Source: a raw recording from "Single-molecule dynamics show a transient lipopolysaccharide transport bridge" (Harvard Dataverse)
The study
The authors label one subunit at a time of the LPS transport machine (LptA, B, C, D or E), which carries LPS from the inner to the outer membrane, and film single molecules in bacteria (inferred to be live Escherichia coli). Other datasets in the collection include arabinose induction of LptC variants and LpxC inhibition, with controls.

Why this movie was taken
It is one of many fast tracking recordings made to compare the subunits; nobody chose it for what it shows. Cells are untreated and no stimulus is recorded. Yellow to white: labelled LptC, the inner-membrane-anchored subunit (tag and dye unknown). Blue: cell bodies from one inverted phase-contrast still taken about 37 s earlier and repeated in every frame, so it cannot show change and may be offset. TIRF lights only the coverslip side of each cell. 150 frames, 0.10 s apart, 0 to 14.9 s of a 60 s recording; 30.7 µm spot-rich crop, 0.080 µm per pixel. Smoothed, static background subtracted, fixed contrast; no bleach or drift correction. Spots may vanish by bleaching, blinking or leaving the lit zone; some may be dye on the glass. The meaning of "3m" in the file name is unsure.

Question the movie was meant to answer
How do individual labelled LptC molecules behave over time in untreated cells, and does each spot move or stay in place?

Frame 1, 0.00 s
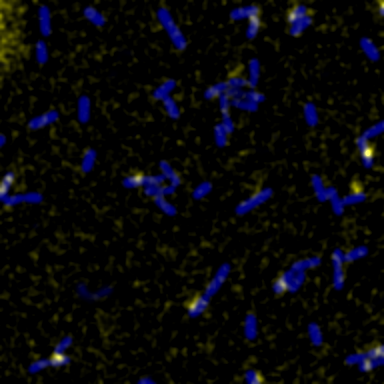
The cells are rod-shaped bacteria, probably *E. coli*, whose outer membrane carries LPS made at the inner membrane. In work on this system, LptB2FG uses ATP to pull LPS from the inner membrane and passes it to LptC, whose single transmembrane helix packs against LptFG and whose periplasmic domain hands LPS to LptA [PMC9972910]. LptA in turn reaches LptD-LptE in the outer membrane, so the docked jellyroll domains form a bridge across the periplasm. This experiment asks how LptC behaves within that machine: an LptC molecule free of the bridge should diffuse along the inner membrane, whereas one linked through LptA to the slow-moving outer-membrane LptDE should stay nearly fixed.

At the start, LptC is detected in only a minority of cells, as one or a few spots each, consistent with sparse labelling and with TIRF reaching only the lower cell surface. One cell holds a compact, bright LptC spot between mid-cell and its pole, and a cell cluster has another; elsewhere the signal is dimmer and more spread out, perhaps from molecules moving during the exposure. One spot lies just beside its cell outline, but LptC across the field sits about 0.4 µm to the same side of the earlier-recorded outlines, so this is more likely LptC on its cell than dye on the glass. A single frame cannot separate held from mobile molecules.

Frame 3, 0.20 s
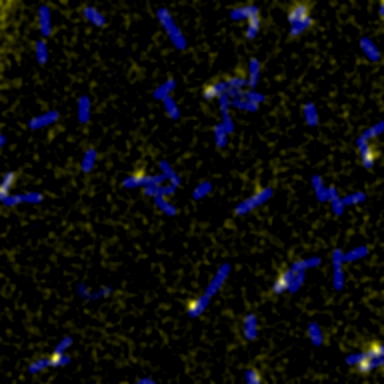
Over these 0.2 s, LptC molecules begin to differ in behaviour, though the interval is too short to sort them firmly. A free single-helix inner-membrane protein, with a diffusion coefficient near 0.1 µm²/s in other work [PMC6320335], could wander up to about 0.3 µm in this time, while LptC docked through LptA to LptDE should barely shift. LptC also forms a stable complex with LptB2FG in other work [PMC6744409], so unbridged molecules may move in that larger complex, somewhat more slowly than a lone helix. The LptC spots in the crossed cells and in the small cluster near the pole remain within roughly 0.2-0.3 µm of their starting places. The bright LptC near one cell's pole moves about 0.3 µm poleward and dims, compatible with membrane diffusion but not proof of it.

In several other cells, LptC signal stays smeared along the body, probably because molecules travel during each exposure. A new LptC spot sharpens at one cell tip in the large cluster, perhaps by entering the lit zone or slowing there. The spot beside its cell fades within two frames, through bleaching, blinking or departure.

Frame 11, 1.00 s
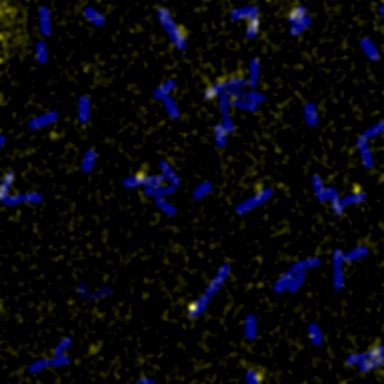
LptC now shows both behaviours more clearly. One molecule in the mid-field cluster stays within about 0.2 µm over 0.8 s, and the tip spot of the large cluster also persists, though fluctuating. Free diffusion at the rate assumed earlier could carry LptC up to about 0.6 µm, so these are probably held, plausibly by bridges to LptDE, although a pole can also confine a molecule. The LptC beside its cell, lost at 0.2 s, is back within about 0.1 µm of its old place by 0.4 s and then stays put; a blinking dye on a held molecule is the simplest reading.

In the long cell, polar LptC dims from 0.5 to 0.9 s but remains detectable within about 0.3 µm, then brightens in nearly the same place. That suits a flickering dye, or brief smearing, on a molecule that stays near the pole, better than release and recapture; the pole itself could keep it there.

LptC in the crossed cells fades to almost nothing by 0.3 s and in the small cluster disappears by 0.5 s, without visible travel, which favours bleaching or blinking. Such brief tracks cannot measure how long LptC stays docked.

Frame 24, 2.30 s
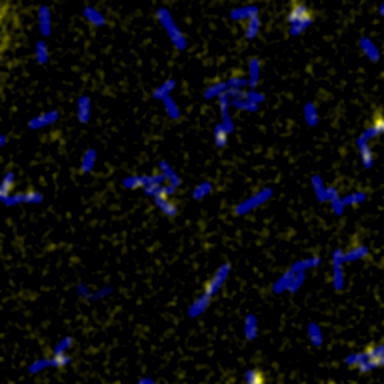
LptC is again a mixture of held and changing signals. The LptC beside the branched group's end cell stays within about 0.2 µm until it is lost near 1.9 s, having been held for about 1.4 s without a gap; free diffusion at the assumed rate would almost never stay so close for so long, so this is one of the better cases for docking through LptA to LptDE. At the cell on the lower edge, LptC also stays near one place, but its signal roughly doubles from 1.9 s. A second molecule probably joins it there, and the field's edge cuts through the spot, so this is not a clean view of one docked molecule. A bright spot appears by 1.9 s in a cell at the field's side edge and holds to within about 0.3 µm until 2.3 s, too briefly to separate docking from slow diffusion.

In the long cell, polar LptC fades by 1.2 s and a spot appears at mid-cell at 1.4 s, 2.2 µm away. One membrane protein is unlikely to travel that far so quickly, so this is probably a second molecule. The mid-cell spot fades, then returns nearly in place by 2.1 s, consistent with blinking or another arrival.

The spots previously followed in the mid-field cluster and at the large cluster's tip disappear by 1.4 s. Bleaching could produce these losses as easily as undocking.

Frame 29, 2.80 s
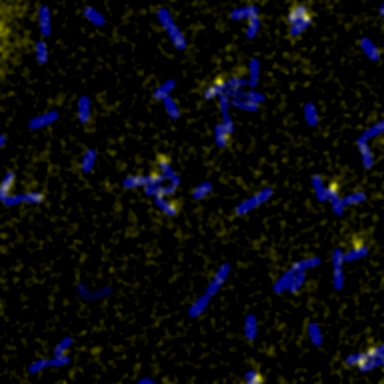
LptC keeps showing held positions amid rapid turnover of signal. In the lower-right cluster, two LptC molecules about 1.2 µm apart each stay within about 0.2 µm from 2.5 to 2.8 s. New signals beside one arm of the T-shaped group and in the branched group also stay close to where they appear. The first sharpens from a haze, as expected if a mobile molecule slowed or docked, but a noise fluctuation could look similar. At the lower-edge cell, LptC keeps its place while its signal falls from a peak at 2.4 s, so the doubled brightness there did not last; loss of one of two labelled molecules would explain it.

One molecule in the edge pair's lower cell brightens at 2.4 s, shifts about 0.5 µm toward the neighbouring cell by 2.6 s, then fades by 2.8 s, compatible with membrane diffusion. In the large cluster, a spot appears about 0.8 µm from the previous one within 0.1 s, too far for the assumed diffusion, so probably a second molecule.

The long cell's mid-cell LptC disappears by 2.6 s without visible travel, so bleaching, blinking and undocking remain indistinguishable.

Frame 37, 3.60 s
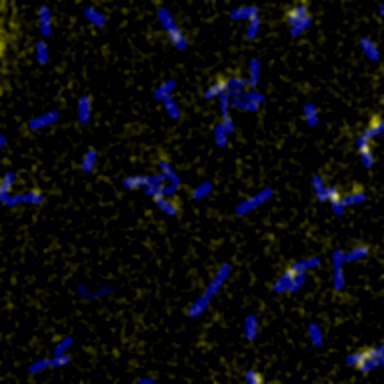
LptC now shows one molecule on the move beside several that stay put. In the branched group, the LptC spot shifts about 0.5 µm in 0.3 s, dims, then brightens by 3.6 s roughly 0.7 µm from its position at 2.8 s. The assumed free diffusion could take it that far, so this molecule is probably undocked for at least part of the time. The dim phase also allows a second molecule to have replaced it.

One LptC molecule in the lower-right cluster stays within about 0.2 µm, now for about 1.1 s since 2.5 s, a span in which freely diffusing LptC would nearly always have strayed further; docking through LptA explains it well. The LptC at the T-shaped group's tip stays within about 0.15 µm until 3.3 s, then fades by 3.5 s without visible travel, so its stay of nearly 1 s also looks held but its end could be bleaching.

The lower-edge LptC persists near its place, dimmer and less compact than before. In the edge pair, LptC flickers in the upper cell, while a spot in the lower cell strengthens from 3.3 s and stays within about 0.3 µm, too briefly to distinguish docking from slow diffusion.

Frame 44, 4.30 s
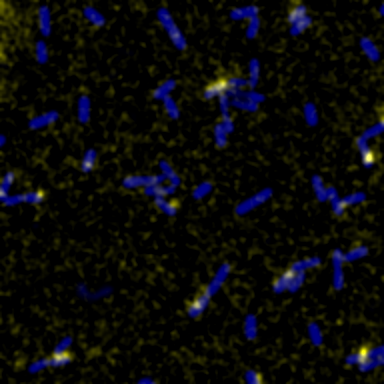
LptC in the edge pair's lower cell appears to switch from held to mobile. It stays within about 0.2 µm until 4.0 s despite flicker, then shifts about 0.7 µm toward the pole by 4.3 s. Free diffusion at the assumed rate would typically give 0.35 µm, so this is a large but plausible excursion. Loss of the LptA link to LptDE could free LptC this way, but the spot dims at 4.1 s, so a second molecule could have replaced it.

Nearby, in the branched group next to this pair, LptC creeps about 0.9 µm in 0.7 s in mostly small steps while staying visible, which argues for membrane diffusion rather than dye on glass. The upper cell's LptC moves toward the edge of the field and is lost there.

The lower-right cluster's held LptC stays in place to about 4.0 s and is then lost without visible travel, so undocking and bleaching cannot be told apart. Lower-edge LptC remains near its place but dim. In the large cluster, LptC fades and returns at nearly the same place, while new signals strengthen near one pole of a long cell; blinking, recapture or new arrivals could explain these.

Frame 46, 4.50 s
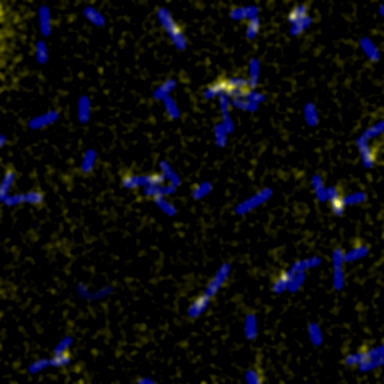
LptC in the branched group that crept earlier now brightens into a compact spot, yet still shifts about 0.4 µm in 0.2 s. The assumed free diffusion would typically give up to about 0.3 µm, so nothing here shows the molecule slowing or docking.

In the edge pair's lower cell, LptC near the pole disappears at 4.4 s and returns dimmer within about 0.3 µm at 4.5 s. Blinking, brief departure from the lit zone, or a second molecule could explain this, which weakens my earlier reading of a held-to-mobile switch there.

In the long cell, LptC moves about 0.4 µm inward from the pole along the cell axis while staying visible, compatible with inner-membrane diffusion. In the mid-field cluster, LptC at one tip appears at 4.4 s, and another spot strengthens 2.2 µm away at 4.5 s; this distance points to separate molecules. The lower-edge LptC fades to haze, leaving bleaching and undocking unresolved.

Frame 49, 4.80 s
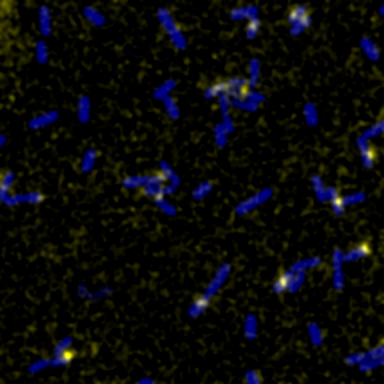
Several LptC molecules pause after moving, too briefly to say whether they dock. In the branched group, the LptC that crept earlier stays within about 0.2 µm for 0.3 s, but a freely diffusing molecule confined to a narrow cell would do this about one time in four. The long cell's LptC, after moving inward from the pole, also holds to within about 0.15 µm. It sits away from the very pole, in the shorter half of the cell near its constriction, so polar confinement explains it less well than a link through LptA to LptDE. Both stays are short, and slow diffusion remains possible.

In the small cluster, LptC nearly disappears at 4.6 s and returns nearby at 4.7 s, probably by blinking. LptC sharpens from haze beside the lower crossed cells, then drifts about 0.3 µm, which argues against dye fixed to glass. A spot appears at the T-shaped group's cell tip, while the mid-field cluster's tip spot is lost; arrival, bleaching and dye blinking cannot be separated.

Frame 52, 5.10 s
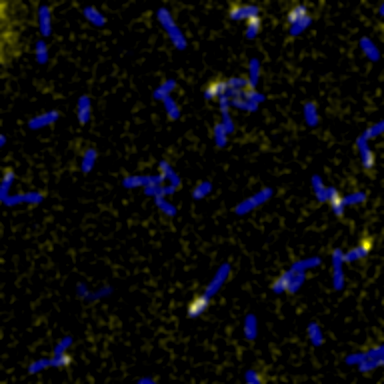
LptC in the long cell turns out to be two molecules rather than one in motion. One stays near its place in the shorter half of the cell, while a second brightens at the pole from 5.0 s, and by 5.1 s the two overlap into a stretched signal with its peak toward the pole. The stay I suggested there is therefore not broken, and docking through LptA remains possible, though slow diffusion does too. In the branched group, LptC remains within about 0.3 µm, now for roughly 0.6 s; about a third of freely diffusing molecules would do the same, so capture there is unproven.

In the edge pair's lower cell, LptC moves about 0.5 µm poleward over 0.3 s while visible, consistent with inner-membrane diffusion. The T-shaped group's tip LptC brightens but shifts only about 0.3 µm, leaving polar confinement possible.

LptC in the small cluster and lower crossed cells fades, with no clear travel before dimming; bleaching, blinking or loss of docking remain possible.

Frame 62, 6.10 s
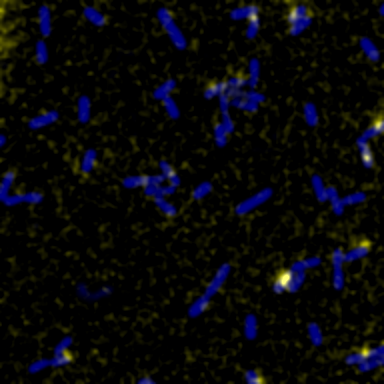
LptC is caught mostly in its held state here, and several losses look more like dye behaviour than release. In the lower crossed cells, LptC regains brightness by 5.3 s and stays within about 0.2 µm until 6.1 s, when the assumed free diffusion would very rarely stay so close. Having drifted earlier, it probably docked, so its fading at 5.1 s was more likely a blink than undocking. In the edge pair's lower cell, LptC also settles, remaining within about 0.4 µm for 1 s, although the nearby pole could confine it.

In the long cell, the two LptC molecules separate clearly at 5.2 s, 0.9 µm apart. The polar one is gone by 5.3 s, while the inner one keeps its place and fades by 5.8 s without visible travel, which favours bleaching. LptC in the branched group disappears by 5.9 s, also without clear travel. The T-shaped group's tip LptC vanishes and returns near its old place.

In the small cluster, LptC has been visible at one position since about 5.4 s and brightens strongly by 6.1 s; a second molecule joining it, or a sharper in-focus stay, could explain this.

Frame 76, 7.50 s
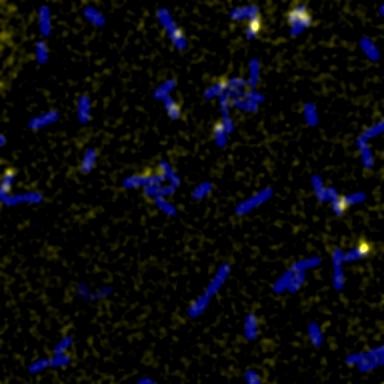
LptC shows both modes side by side. At the T-shaped group's tip there are at least two labelled LptC molecules, so my earlier single-molecule reading was too simple there. One stays near the tip while the other, 1 µm inside it at 6.2 s, creeps about 0.8 µm toward it by 7.1 s in small steps, visible in every frame. That is the steady wandering expected of an undocked molecule in the inner membrane. One bright spot remains by 7.3 s, so the two have merged to within the optical limit or one has bleached.

In the large cluster's lower cells, LptC appears near one place at 7.0 s and a second spot lights up about 1 µm away at 7.1 s; both are visible at 7.2 s, so these are two molecules rather than one that travelled. In the branched group, a signal returns by 6.8 s and stays within about 0.6 µm until 7.5 s; slow or free diffusion could also do that, so docking through LptA is unproven.

The small cluster's bright LptC stretches along the cell and splits into two spots about 0.8 µm apart at 6.3 s, so two molecules were present. Both have faded by 6.8 s, which does not distinguish release from bleaching.

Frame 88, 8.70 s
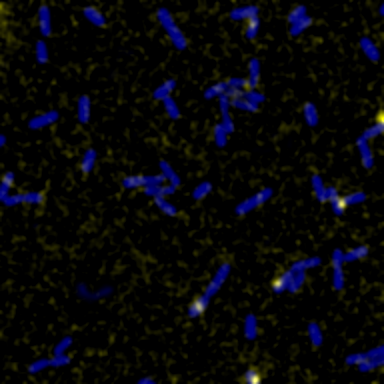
LptC at the T-shaped group's tip gives the steadier hold in this interval. It stays within about 0.3 µm from 7.5 s, weakens, and disappears by 8.6 s without visible travel. Free LptC would seldom stay so close for over a second, so docking through LptA to LptDE is plausible, though the nearby pole could also confine it; bleaching fits its loss better than release.

The branched group's LptC is looser. It was already there at 6.8 s and remains in the same part of the cell to 8.7 s, but wanders over about 0.6 µm and dims at 8.3 s before returning at 8.4-8.5 s. A slowly diffusing or pole-confined molecule, or a replacement, would explain that as well as docking.

Turnover continues elsewhere. LptC in the edge pair's lower cell is seen at 7.6 and 7.7 s only, while a bright spot settles beside the upper cell from 8.3 s. The lower-edge cell regains LptC by 7.9 s, loses it at 8.1 s and shows it nearly in place from 8.3 s, probably a blink. New spots at 8.6-8.7 s near the pole of the long, constricted cell and at the tip of the small cluster beside it are too recent to classify.

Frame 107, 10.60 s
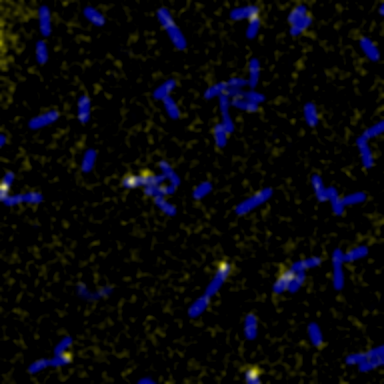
LptC in the small cluster beside the constricted cell stays bright for a second but is not fixed. Its signal appears by 9.3 s and wanders over about 0.6 µm until 10.3 s, often as two unresolved lobes, then fades to haze by 10.6 s. Free diffusion inside a short cell would cover a similar distance, so two mobile or slowly moving LptC molecules fit better than docking through LptA to LptDE. In the left-edge cell, LptC signal recurs near one place from 9.0 s with gaps and settles to within about 0.3 µm from 9.9 s, a better candidate for a held molecule.

The constricted cell's polar LptC holds until 9.3 s and then vanishes; LptC near the opposite pole by 10.3 s, 3.7 µm away, is almost certainly another molecule.

Signal returns at the T-shaped group's tip by 9.0 s, so I leaned too far toward bleaching there; blinking or a new arrival fits better. It then shifts about 0.8 µm by 10.0 s, which argues against dye fixed to glass. The branched group's LptC disappears by 9.0 s, with only a brief return at 10.1 s.

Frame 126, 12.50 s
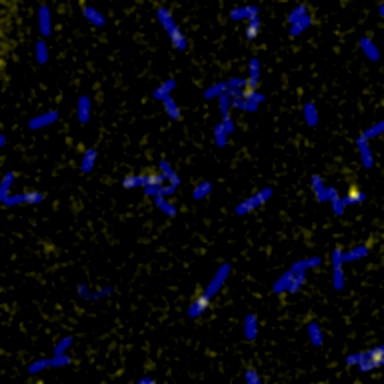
One LptC molecule stays held for more than a second while others shift or multiply. In the mid-field cluster, two LptC molecules sit about 1.2 µm apart at first; one is lost by 10.9 s, while the other stays within about 0.3 µm until 12.1 s, with almost no spread between frames. Free LptC would rarely remain so close, so docking through LptA explains it well. Lower-edge LptC is less steady, wandering over about 0.6 µm, as slow or free diffusion would allow.

In the bent pair at the upper edge, LptC shifts only slightly at first, then appears about 0.8 µm further along the lower cell within 0.1 s at 12.0 s and is still there at 12.5 s. That step is too long for the assumed diffusion, so a replacement molecule is likelier than release.

In the small cluster beside the constricted cell, LptC signal recovers by 10.9 s, so its earlier haze did not mark a lasting loss. It splits into two spots about 1 µm apart at 11.2-11.3 s, showing two molecules, and disappears by 11.9 s. The constricted cell's polar LptC lasts from 10.3 to 11.7 s, drifting about 0.5 µm inward before it vanishes; the spot seen from 12.3 s near the constriction, almost 3 µm away, is probably another molecule.

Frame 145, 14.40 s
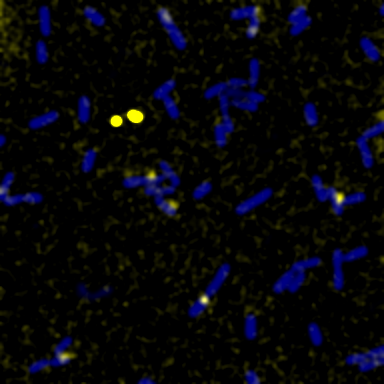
Held LptC dominates this interval. In the branched, zigzag group, LptC holds within about 0.2 µm from 13.4 to 14.4 s, and in the mid-field cluster another stays within about 0.3 µm from 13.5 s; free LptC would rarely remain so close for a second, so docking through LptA to LptDE is a good explanation for both. A second signal about 1.4 µm from the first at 13.8 s shows that the zigzag group has at least two molecules. At one isolated cell's pole, LptC stays within about 0.2 µm from 13.2 to 13.9 s and then is lost by 14.2 s, where the pole could also confine it.

In the constricted cell, LptC lingers for 1.9 s in the shorter half, roughly 0.5 µm from the constriction. It dims from 13.4 to 13.7 s, returns nearly in place and wanders over about 0.5 µm, so a slowly moving molecule with a blinking dye fits at least as well as a docked one.

LptC in the lower-right cluster stays near one place until 14.0 s, then is lost, leaving bleaching and undocking unresolved. In the bent pair, LptC now shows two signals at once, about 1.7 µm apart, so at least two molecules are present there.

The two saturated spots between cells appear in one frame only, probably a detector hit or passing debris rather than LptC.

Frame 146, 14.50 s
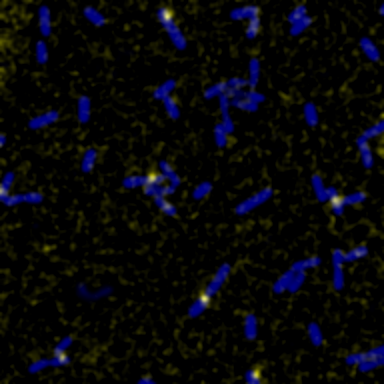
Over this 0.1 s step, most LptC molecules neither leave nor clearly travel. The assumed free diffusion predicts only about 0.2 µm, so one step is a weak test of docking. The mid-field cluster's upper LptC shifts less than about 0.2 µm and extends a stay of about 1 s, as expected for a molecule linked through LptA to LptDE. The constricted cell's LptC also shifts only about 0.1 µm, but it has been edging toward the constriction for some frames, so it is the weaker case.

LptC in the zigzag group moves about 0.3 µm and broadens slightly, which could be an early sign of mobility or just localisation error. In the mid-field cluster, the lower signal dims and lies about 0.5 µm away, perhaps a moving molecule or a second one.

Near the pole of a long cell at the upper edge, LptC brightens in place, and a spot appears in a lower-edge cell, through arrival, entry into the lit zone or dye recovery. Both bent-pair signals fade without clear travel, so bleaching, blinking and release remain unresolved.

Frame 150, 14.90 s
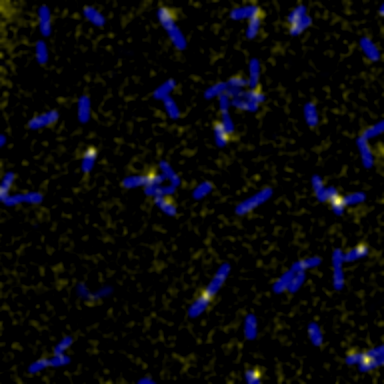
LptC ends the clip still in a mix of held and moving states. In the zigzag group, LptC nearly disappears at 14.6 s, then recovers to full brightness at 14.8 s within about 0.2 µm of its old place. A blinking dye on a docked molecule is the simplest reading, which weakens my earlier hint of mobility, though replacement is possible. In the mid-field cluster, the upper LptC stays within about 0.2 µm over 0.4 s, completing a stay of about 1.4 s that free diffusion would rarely allow. The lower one remains visible as it shifts about 0.5 µm, so it is probably diffusing in the inner membrane.

LptC in the constricted cell drifts about 0.3 µm further toward the constriction, continuing a slow movement that argues against a fixed bridge there. At an isolated cell's pole, LptC returns at 14.7 s within about 0.3 µm of where it stood a second earlier, perhaps a blinking docked molecule, a new arrival, or one confined by the pole. The large cluster's lower cells regain elongated signal, from movement or two molecules.

LptC is lost from the lower-left group at 14.7 s without clear travel, leaving bleaching and release unresolved.

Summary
LptC sits in the inner membrane and receives LPS from the ATP-driven LptB2FG. In other work, it passes LPS to LptA, which bridges to LptDE in the outer membrane. A bridged LptC should stay nearly fixed, whereas a free one should diffuse.

This movie shows both behaviours. Some LptC stays within 0.2-0.3 µm for one to two seconds: beside the branched group to 1.8 s, in the lower-right cluster from 2.5 to about 3.8 s, in the lower crossed cells from 5.3 to 6.9 s, and in the mid-field cluster from 10.7 to 12.1 and 13.5 to 14.9 s. Other LptC travels: it creeps about 0.9 µm in the branched group from 3.6 to 4.3 s and about 0.8 µm toward the T-shaped group's tip from 6.2 to 7.1 s. Most lie between, wandering by about 0.2 µm rms over a second or more, whereas spots of outer-membrane LptE in a companion recording wander by only about 0.06 µm. No uninterrupted track proves docking or release. Several apparent moves were two molecules lighting in turn. Most signals vanish without visible travel, and new ones appear throughout, so bleaching, blinking and replacement obscure how long bridges last. No overall trend developed, as expected in untreated cells.

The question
Partly answered. Individual LptC molecules do not all behave alike: a minority hold position for one to two seconds, others move, and many wander slowly in a small area. Holding is clearest at 0.4-1.8, 2.5-3.8, 5.3-6.9, 10.7-12.1 and 13.2-14.9 s; movement is clearest at 3.6-4.3, 4.8-5.1 and 6.2-7.1 s. The hold-then-move sequence in the edge pair at 3.6-4.3 s is ambiguous because the spot dimmed.

Docking through LptA is my interpretation, since neither LptA nor LptDE is visible here, and LptC moving slowly within an unbridged LptB2FGC complex could account for some of the slow wandering. The movie cannot give bound fractions or lifetimes: tracks are short, dye losses resemble release, and poles confine molecules. Dye on the glass is a smaller worry, because nearly all bright spots fall on cells once the outlines' shared 0.4 µm offset is allowed for. The free-diffusion rate I compared against was taken from other single-helix proteins, and a narrow cell keeps even free molecules closer than open diffusion would.

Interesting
First, LptC signal returns to the same places after gaps. In the constricted cell, LptC occupies one spot in the shorter half at 4.4-5.6 s and again from 12.3 s, within about 0.2 µm at first, after nearly 7 s without it; the T-shaped group's tip region lights at least four times. These could be long-lived bridge sites visited repeatedly, blinking dyes, or places where TIRF contact is best. Confidence is low to moderate. Co-imaging LptD, and measuring the dye's blinking in fixed cells, would separate them.

Second, that recurring LptC lies roughly 0.5 µm from the cell's constriction and drifts toward it by 14.9 s. LPS delivery might favour division sites, but one cell with an offset outline is weak evidence, and the molecule is near the constriction rather than on it; confidence is low. Mapping many tracks against an FtsZ marker would test this.

Third, several isolated cells show no distinct LptC spot in the whole clip, while other cells light repeatedly. Copy number or labelling could differ between cells, although clusters simply contain more cells and TIRF contact may vary. I am fairly confident of the unevenness, not its cause. Total-protein staining and single-cell counts, with matched cell-depth imaging, would test it.

